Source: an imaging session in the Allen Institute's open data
# An extra beat in the visual cortex of an impatient mouse

This mouse could not wait. Its job was to lick when a flashing picture changed, but it licked about every three seconds anyway, and each early lick postponed the change. A picture meant to flash about four to twelve times stayed for a median of 37 flashes, and once for 191, more than two minutes. The animal thereby ran its own experiment on what visual cortex does with something it has seen over and over.

The cortex did not simply go quiet. When the mouse sat still, neurons from layer 1 down to 318 µm fell together after a repeat and then rebounded, in an extra beat that came when the screen was already blank. Running or licking nearly erased it. About a third of the cells ramped up when a flash was missing, as if the flashes had been holding them down, and licks made at rest were followed by a broad lull. Which picture was on the screen remained easy to read from the population throughout, but the time course of its activity depended heavily on what the animal was doing.

## The circuit and the experiment

Primary visual cortex receives the retinal image through the thalamus, chiefly in layer 4, and passes it up to layers 2 and 3. Above these lies layer 1, where a few inhibitory neurons sit among dendrites and fibres from distant brain regions. In this 20-week-old male, excitatory and inhibitory neurons alike carried a fast calcium indicator, jGCaMP8s, concentrated in the cell body. The two classes cannot be told apart here.

The recording followed 1,509 neurons in a column 400 µm wide, at eight depths from 42 to 318 µm, about 9.5 times a second. Activity is given as percentage change in fluorescence (ΔF/F). Because the flashes fell at varying moments within the scan, averages resolve finer timing than single frames do.

For an hour, one of eight natural images from the training set appeared for 0.25 s in every 0.75 s, with grey in between. A lick after a change earned water. Occasionally, 138 times in all, a flash was left out. Five minutes of grey screen came before and after the task, and ten showings of a short film ended the session.

The mouse cut short 984 of 1,082 trials by licking early, so it saw only 86 changes. It did use its eyes. After five or more flash cycles without licking, it licked at 74 of 80 changes, against 45% of repeats. It ran during about a quarter of the flashes.

## At rest, cells rebound after the image has gone

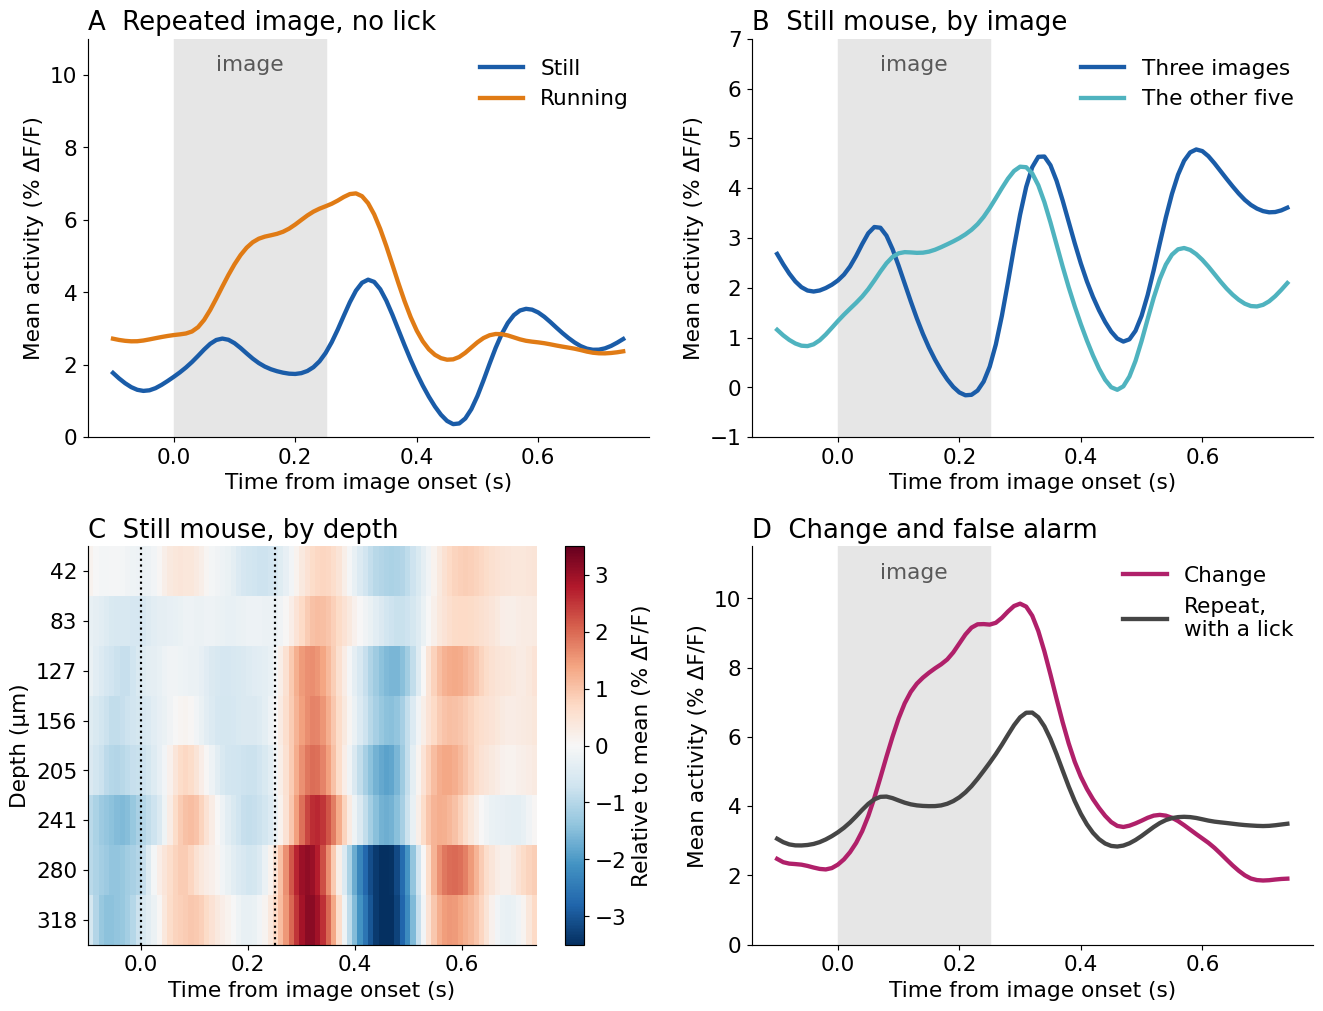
In the still mouse, average activity peaked 0.09, 0.33 and 0.59 s after an image appeared, a spacing equivalent to 4 Hz (panel A). Between the second and third peaks it fell to its lowest level of the whole cycle, at 0.47 s. It then rebounded by 3.3% ΔF/F, although nothing had happened on the screen for a third of a second. All eight images produced this rebound, at sizes from 1.8 to 5.2% ΔF/F. Only three gave three clear beats, however. For the other five, the first two largely merged (panel B).

The fall and rebound were shared by 63% of cells, including 56% of those that no image drove. No cell showed the opposite pattern. All depths fell and rebounded at about the same moments, most strongly at 280 and 318 µm (panel C).

So widespread a signal could be glow from out-of-focus neighbours, and part of it probably is. But 28% of cells kept the pattern after all the light from their surroundings was subtracted. Large, abrupt calcium rises in single cells were about four times as frequent in the rebound as in the trough. The wheel was almost motionless and the mouse was not licking.

Other work has shown that familiar stimuli evoke oscillations near 5 Hz in the membrane voltage and firing of mouse visual neurons, and has linked them to strengthened connections within cortex (Gao, Lim and Chubykin, 2021). The beat here may be related. A likely mechanism is that each volley recruits slow inhibition, and that cells in cortex or thalamus fire together as it wears off.

This is at most a heavily damped ring. The beats died out when a flash was omitted, and the long grey periods held no 4 Hz peak. The image also lasted a quarter of a second, so the first two peaks could be plain responses to its arrival and disappearance. Only the third clearly needs the visual system to supply its own timing.

## Running and licking break the beat

When the mouse ran, the same images produced one sustained wave, with no dip in the middle. The rebound shrank from 3.3 to 0.55% ΔF/F. It was smaller during running in all 26 stretches of a single image that contained enough of both states, so neither the choice of image nor slow drift explains the difference.

A lick did nearly as much. When a stationary mouse licked at a repeat, the rebound was 0.9% ΔF/F. After a change it was 0.1% (panel D), but the mouse licked at almost every change, so the lick may be responsible. Changes did have an earlier effect of their own. Between 0.08 and 0.20 s, before the usual lick, activity climbed by 2.9% ΔF/F for a change but stalled for a repeat that was about to draw a lick.

Repetition within the session did little to build the beat. The rebound was 3.1% ΔF/F within the first twenty repeats and 3.6% beyond the eightieth, and it weakened from 4.0 to 2.8% over the hour.

The probable switch is arousal. Neuromodulators released during movement are known to push thalamus and cortex away from rhythmic bursting and towards steady firing. The dependence on state looks sharper here than in the studies reviewed by Gao and colleagues, where such oscillations persisted in moving or aroused mice. Without a measure of the pupil, movement and arousal cannot be told apart in this animal.

## Long repetition lowers the response to a floor

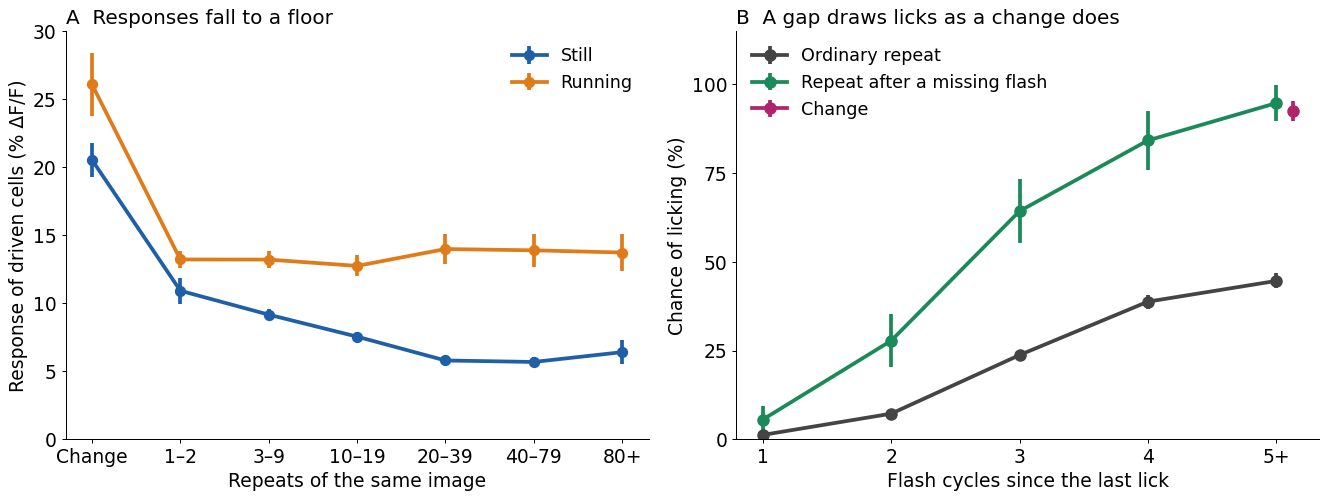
At least one image drove 45% of cells, meaning a reliable rise of more than 5% ΔF/F. Half of these cells answered only one of the eight. Their response averaged 21.5% ΔF/F when their image first appeared and 12.4% on the very next flash.

What followed depended on state (panel A). In the still mouse the response kept sliding, to about 6% ΔF/F by the twentieth to fortieth repeat, and then fell no further. In the running mouse it stayed at 13 to 14% from the first repeat to beyond the eightieth. A change therefore stood about 3.5 times above a long-repeated image at rest, but only 1.9 times above it during running.

The slow slide is less certain than the first drop. Early repeats coincided with drinking, so fading arousal could contribute. Running also tended to be faster late in a stretch, and allowing for speed weakened the contrast between the two slopes.

Cells seldom went the other way. Between early and late repeats, 12% of driven cells declined reliably and 1% grew, no more than chance would give. This differs from adaptation to a step in contrast, where as many cells gain sensitivity as lose it (Heintz and colleagues, 2022).

The weakened response carried less information, but the population had plenty to spare. Beyond the fortieth repeat, in the still mouse, all the cells together identified the image on 97% of single flashes, against 98% at a change. Random groups of 100 cells managed only 62%, against 82% at a change and 77% for late repeats during running.

The quick drop probably reflects depression of the synapses that carry that image. Running is known to raise visual gain (Niell and Stryker, 2010), and here it may do so partly by removing the pause that cuts the resting response to some images short.

## A third of the cells ramp up when a flash is missing

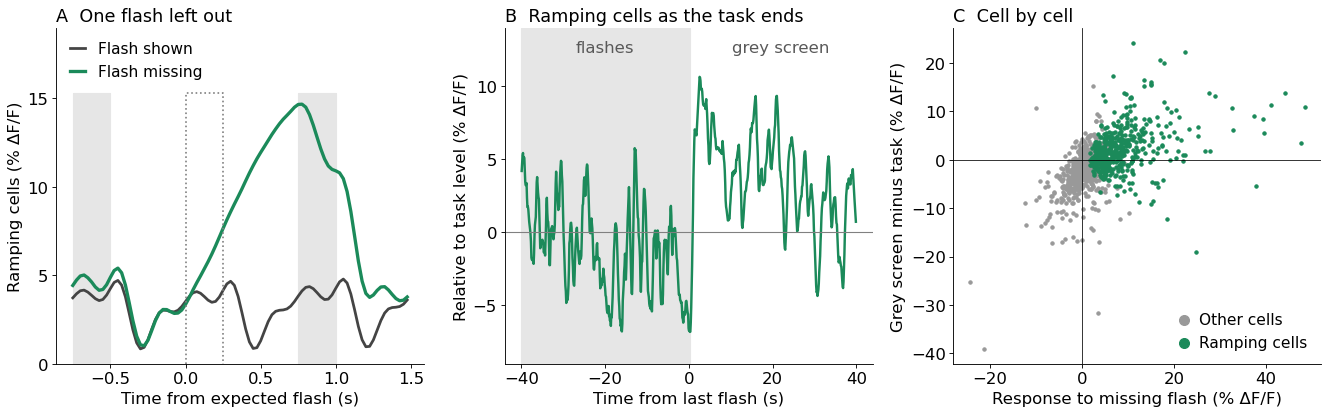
When a flash was left out, 499 cells, or 33%, became more active, and only 4% became less so. The rise averaged 8.8% ΔF/F. It was a steady ramp that continued until the next image cut it off (panel A). Movement did not cause it, since it was larger in a still mouse that was not licking (11% ΔF/F) than in a running one (6%).

In this task, such ramps are best known in the inhibitory neurons that express the peptide VIP, whereas ramping between flashes was reported to be rare in excitatory cells (Garrett and colleagues, 2020). VIP cells make up only a few percent of cortical neurons. Even the 22% of cells that ramped after full subtraction of surrounding light are far too many, so excitatory cells very probably take part.

The ramp could signal a broken expectation, but the evidence favours release from suppression. When the flashes ended for good, the same cells rose by 8% ΔF/F and were still 4% above their task level 10 to 30 s later (panel B). That happened only once. Across all cells, however, the size of the ramp also predicted how much more active a cell was on the long grey screen than during the task (rank correlation 0.56, panel C). This held, more weakly, for the grey period before any flash had been shown. Electrical recordings in the same task likewise found ramps with no break at the expected moment, including in pyramidal cells (Nitzan and Buzsáki, 2025).

Two results show that this is more than a return to rest. The ramp overshot the cells' long-term grey level, which lay only 2.3% ΔF/F above the task level. And a full second after the last image had vanished, the population still identified it in 55% of omissions, against 13% for shuffled labels. A reasonable guess is that each image leaves its own pattern of inhibition and fatigue, from which cells rebound. Lingering calcium may also contribute.

## After a gap, cells partly recover and the mouse licks

One missing flash raised the next response of driven cells to 12.9% ΔF/F, against 9.0% expected for an ordinary repeat in the same circumstances. That is about a third of the way to the response to a change. The gain was gone one flash later.

The mouse answered this unchanged image as it did a change (panel B of the second figure). Having waited five or more cycles, it licked at 18 of 19 such flashes, against 45% of ordinary repeats. After three cycles the figures were 64% and 24%. These licks were also fast, with a median delay of 0.30 s, against 0.33 s for real changes and 0.38 s for ordinary false alarms.

The recovered response alone does not explain them. After waits of three or more cycles, ordinary repeats that evoked at least the typical post-gap response drew licks only 37% of the time, against 76% after a gap. The cue might instead be the ramp, or simply the longer blank.

Nor were ordinary false alarms set off by unusually strong responses. The early response of driven cells told a change from a repeat with a score of 0.89, on a scale where 0.5 is chance and 1 is perfect. It told repeats that drew a lick from those that did not with a score of 0.51. Elapsed time seems to have made the mouse ready, after which any flash could trigger a lick.

## Activity climbs before a lick and, at rest, drops after it

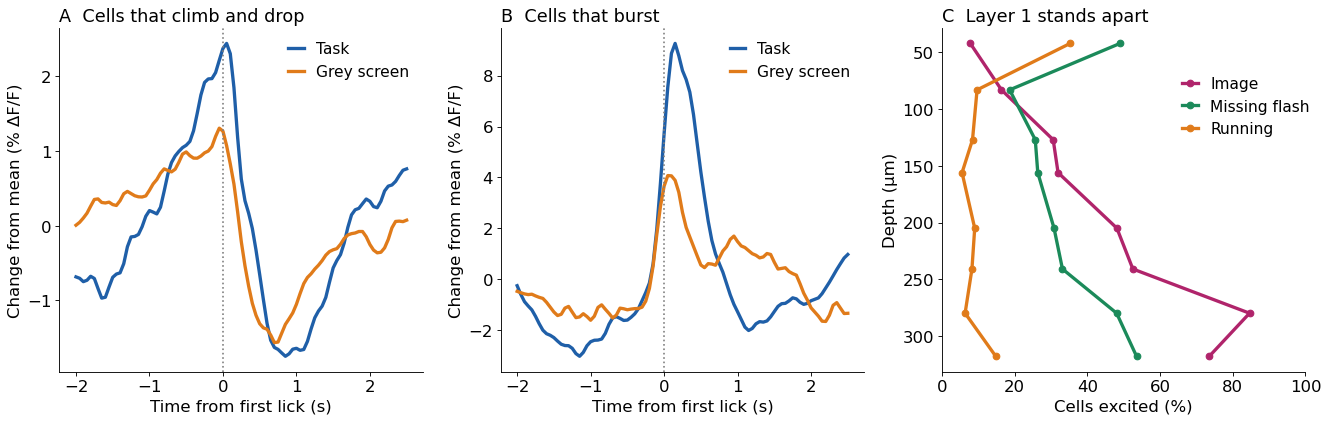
The three-second licking habit left its own mark. Beyond the response to the flashes, 63% of cells climbed during the second and a half before an unrewarded lick and dropped afterwards, reaching a low at about 0.85 s (panel A). The share was 27% with all surrounding light subtracted. The drop was small on average, 2.8% ΔF/F, but the time these cells spent in large calcium transients fell by 42%. Simple dimming from brain movement would be unlikely to do that.

This lull belonged to the resting animal. It measured 3.7% ΔF/F when the mouse had been still and 0.5% when it had been running. Nearly every lick came with a jerk of the wheel, and jerks without a lick were followed by a drop about 40% as large, so part of the lull follows brief movement in general.

The pictures were not needed. The mouse went on licking at the grey screen, about every four seconds, and the same cells dropped by 2.2% ΔF/F after those licks. Their climb beforehand was weaker there, 0.6% against 2.0% in the task.

It is tempting to call this a timer, but it was a poor one. Activity just before a flash predicted a lick with a score of 0.61. The mouse's recent licking and movement, together with the image on show, scored 0.65, and adding the neurons raised this only to 0.67. After long waits, activity stayed flat until the last half second. Much of the climb is therefore probably recovery from the previous lick, with a small preparatory signal on top.

A smaller group, 97 cells or 6%, burst at the lick and peaked 0.15 s after the tongue touched the spout (panel B). Of these cells, 40% also tracked running, against 7% of the others. They probably report movement or arousal in general. If some are inhibitory, they could cause the lull that follows, but that is a guess.

## Layer 1 follows the animal, and few cells ignore everything

The 51 cells at 42 µm lay in layer 1 and were therefore almost certainly inhibitory. Only four, or 8%, were driven by an image, against 40% of cells at 127 to 241 µm and 79% at 280 to 318 µm (panel C). The deepest figure fits the approach to the thalamic input layer, but is probably inflated by scattered light and by the easier detection of active cells at depth.

Yet 25 of the layer 1 cells ramped when a flash was missing, about the same share as at the deepest levels. Eighteen, or 35%, tracked running in front of the grey screen, four times the 9% found deeper down, probably because of the long-range and neuromodulatory fibres around them. Inhibitory types in the upper layers are known to differ widely in how they follow brain state (Bugeon and colleagues, 2022). Layer 1 still carried the picture. Its cells together identified the image on 45% of flashes, against 55% for equally many deeper cells.

Silence towards eight pictures did not mean blindness. Of the 833 cells that no image drove, 70% followed the film reliably from one showing to the next. Only 153 cells, 10% of the total, were excited by no image, change or omission and did not follow the film. They were concentrated near the surface, making up 35% of cells at 83 µm and about 2% from 241 µm down. Just over half still rose and fell with licking. They were also dimmer than the rest, so some of their silence may be a limit of detection.

## How far this reaches

These are correlations from one session in one mouse, and no mechanism was tested directly. Some light from the screen reached the detector. It confirmed the timing of the flashes and was subtracted, and it cannot explain a rebound that occurs on constant grey. With no unfamiliar images for comparison, the session cannot show that learning created the beat. It does show that the same picture, on the same cells, produces a sustained response in a running animal and a weaker one, followed by a trough and a rebound, in a resting one.

